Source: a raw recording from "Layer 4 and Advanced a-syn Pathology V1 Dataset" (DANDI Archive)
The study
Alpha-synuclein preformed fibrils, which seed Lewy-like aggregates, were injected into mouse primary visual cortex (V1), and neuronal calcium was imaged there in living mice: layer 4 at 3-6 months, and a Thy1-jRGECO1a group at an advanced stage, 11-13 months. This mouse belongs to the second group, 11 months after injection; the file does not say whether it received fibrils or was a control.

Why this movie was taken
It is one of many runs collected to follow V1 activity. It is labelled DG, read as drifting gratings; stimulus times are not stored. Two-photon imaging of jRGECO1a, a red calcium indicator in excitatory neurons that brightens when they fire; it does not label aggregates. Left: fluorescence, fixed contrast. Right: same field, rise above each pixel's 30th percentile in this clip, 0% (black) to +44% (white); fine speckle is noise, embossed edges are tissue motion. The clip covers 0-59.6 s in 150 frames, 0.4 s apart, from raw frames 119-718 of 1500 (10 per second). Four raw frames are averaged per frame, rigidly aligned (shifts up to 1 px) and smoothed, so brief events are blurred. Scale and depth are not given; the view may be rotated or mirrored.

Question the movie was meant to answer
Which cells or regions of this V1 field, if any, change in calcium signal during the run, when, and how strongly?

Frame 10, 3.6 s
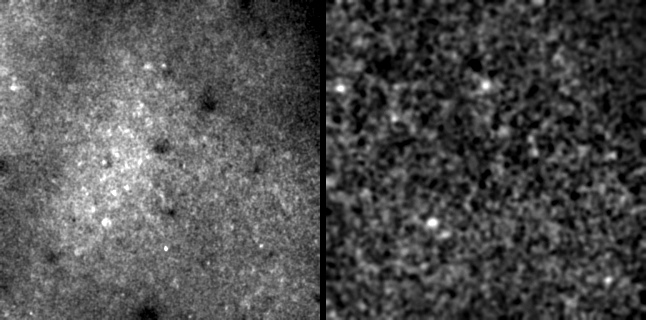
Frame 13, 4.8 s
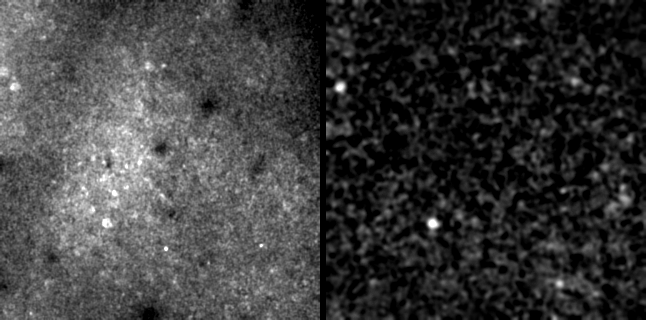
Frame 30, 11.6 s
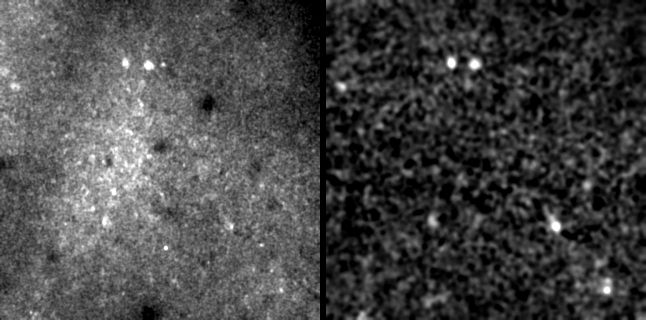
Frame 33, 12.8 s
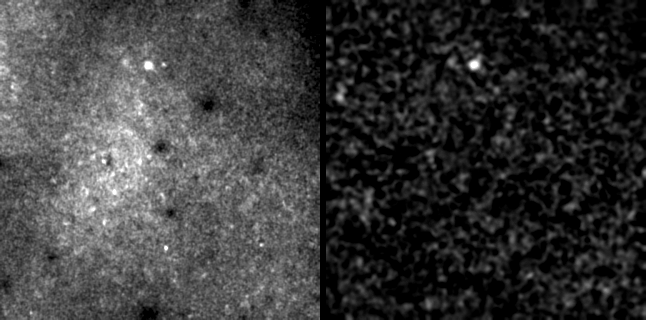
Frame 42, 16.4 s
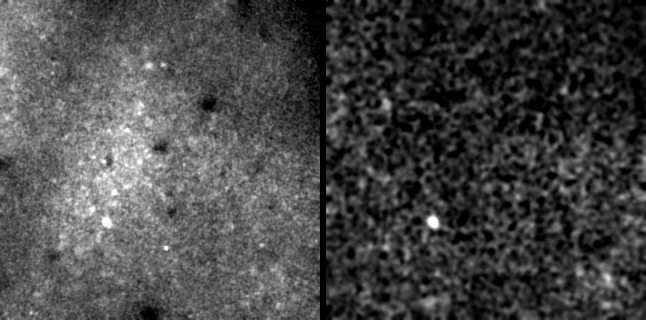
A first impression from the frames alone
The dominant soma alternates long and short gaps, which adds up to a possible cycle of about 12 s. The notes treat this soma as joining some crests irregularly. Its burst onsets are near 3.6, 10.4, 15.2, 22.8, 28.0, 34.8, 39.6 and 47.2 s, so the gaps run about 6.8, 4.8, 7.6, 5.2, 6.8, 4.8 and 7.6 s. They form two interleaved series, 3.6/15.2/28.0/39.6 and 10.4/22.8/34.8/47.2, each spaced about 12 s, or three of the 4 s neuropil cycles. A weak spot at the same site at 50.8 s is close to the next expected time. Two other structures fit partly: the far-side neuron at 11.6, 34.8 and 47.2 s, and an upper-neuropil body near 3.6 and 39.6 s. Inference: the stimulus sequence may repeat every three presentations and this cell may prefer particular ones, so tuning might be recoverable without stimulus times. Against it, the weaker events near 25.6, 31.2 and 56.0 s do not fit, and the pattern was found after the fact.

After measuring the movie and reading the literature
Apparent 12-second rhythm in one neuron is unsupported
One mouse visual-cortex neuron flashed repeatedly with gaps that seemed to alternate long and short, but the pattern breaks down when all its flashes are counted, and this one-minute clip, with no stimulus times, gives no good evidence of a repeating 12-second stimulus sequence.

Two decisive tests could not be run: the other 900 raw frames of this run and the stimulus script were not available. What follows rests on one cell in one 60 s clip, fewer than five 12 s cycles.

Seen: a compact neuron at the lower edge of the neuropil patch has repeated calcium events that survive local subtraction. All 8 of the listed bursts are present, their gaps alternate, and the autocorrelation peaks at 12.0 s (0.44), for three ROI sizes.

The alternation depends on the list. The eight are among about twelve events; 25.6, 32.4 and 56 s were left out, with heights near that of the listed 47.2 s event. With twelve onsets, or the nine crossing 0.2, the alternation is gone (gap correlations -0.12, -0.31). The burst due near 51.6 s is missing, and the 12 s correlation falls from 0.58 to 0.23 between halves. One shuffle leaves p=0.03-0.04 over lags; shuffling presentations gives 0.02-0.07 for lag 3 alone and 0.14-0.39 over lags. The cell was itself chosen as striking.

If the gratings repeated every three presentations, other tuned cells should prefer 12 and 24 s to 16 and 20 s. In 59 other ROIs they do not (-0.001 +/- 0.019). That test would show a strong repeat in a fifth of ROIs but not in a tenth. Evidence the other way: the field's global signal has its best lag at three presentations (p=0.06-0.14 alone, 0.39-0.71 over lags), 1 of 8 other active ROIs repeats at 12 s, and mouse 1226 has a lag-3 global repeat (p=0.01-0.02 alone, 0.12-0.16 over lags). None survives the choice of lag, apart from that ROI's own test (p=0.023), uncorrected for eight ROIs.

A 4 s rhythm in ROIs is present in 5 of 5 grating runs and absent in the one spontaneous run, so it is probably the stimulus; the global signal alone separates them poorly. That the soma follows it is only suggestive (p~0.057).

Processing: averaging four frames and smoothing blur onsets and may merge events, but hold no 12 s step. Both panels clip the soma at large bursts, so heights are lower bounds and amplitude tests are blunted. The short excerpt is the likeliest source of a chance pattern.

Simplest account, inferred: an ordinary V1 neuron answering some gratings in a shuffled or longer order, as in PMC6448874. Tuning, order, behaviour and fibril status are untested.

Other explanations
1. Sequence repeating every three presentations, with this cell preferring some (about 8%). For: the items listed as against above, and the soma's 12 s autocorrelation. Against: 59-ROI contrast, the missed burst near 51.6 s, strong ROIs in the same mouse's other runs at 8, 15.6-16 and 20 s (7 of 23 passing). Sensitivity: spike-in would show a full-amplitude repeat in about 20% of ROIs (0.057), not in 10% (0.012-0.027) or a half-amplitude one in 20% (0.025), given SEM 0.019.
2. Intrinsic, jittered 6 s bursting with 12 s as its multiple (about 12%). For: largest spectral peak 5.9-6.3 s. Against: 6 s autocorrelation 0.39 then -0.33 in the two halves.
3. Running, arousal or eye movement gating responses (about 8%). Untested; none is stored. No other pixel follows the soma above circular-shift chance.
4. Imaging artefact making the bursts themselves (under 2%). Against: one compact soma, local subtraction, shifts at most 1 px.

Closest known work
Nearest opened: PMC6448874 (passages): mouse V1 cells, 8 grating directions in random order within each repetition, 10 Hz. Same: single V1 cells followed through timed gratings. Differs: 3 s grating plus 5 s grey, known times, no fibrils. Left as new: nothing established.
PMC6181368 (passages): Thy1-jRGECO1a mice, V1 responses to 8 drifting directions; same indicator and area, healthy mice, no periodicity claim.
PMC7092962 (passages): grating responsiveness by depth; 16 directions, long blanks.
PMC8643497 (passages): striatal fibril seeding raises somatosensory cortex activity and synchrony; no visual stimulus or cyclic cell.
PMC11023696 (search listing only, not opened): vasomotion entrained by 0.25 Hz stimuli; a lead for the global 4 s signal only.

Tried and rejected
Null: 12 s Fourier power (shuffle p about 0.5); gap-order permutations on longer event lists; trial-set similarity for 4/16/28/40 s (37th-85th percentile) and Mantel test (r 0.04-0.12, p 0.14-0.33); partner map (best r 0.47, null maxima 0.44-0.53). Positive but not surviving a choice of lag: lag-3 trial shuffle for the soma and for global signal in mouse 1226. The reader's partner structures were checked only at positions I guessed: one near x=230, y=225 is largest at 7.6 s, one near x=60, y=106 at 20.4 s. Runs could not be aligned by raw frame number, since crest phase differs. Correction: my first draft said the global 4 s cycle was weak in the spontaneous run; only the ROI comb separates the runs clearly.

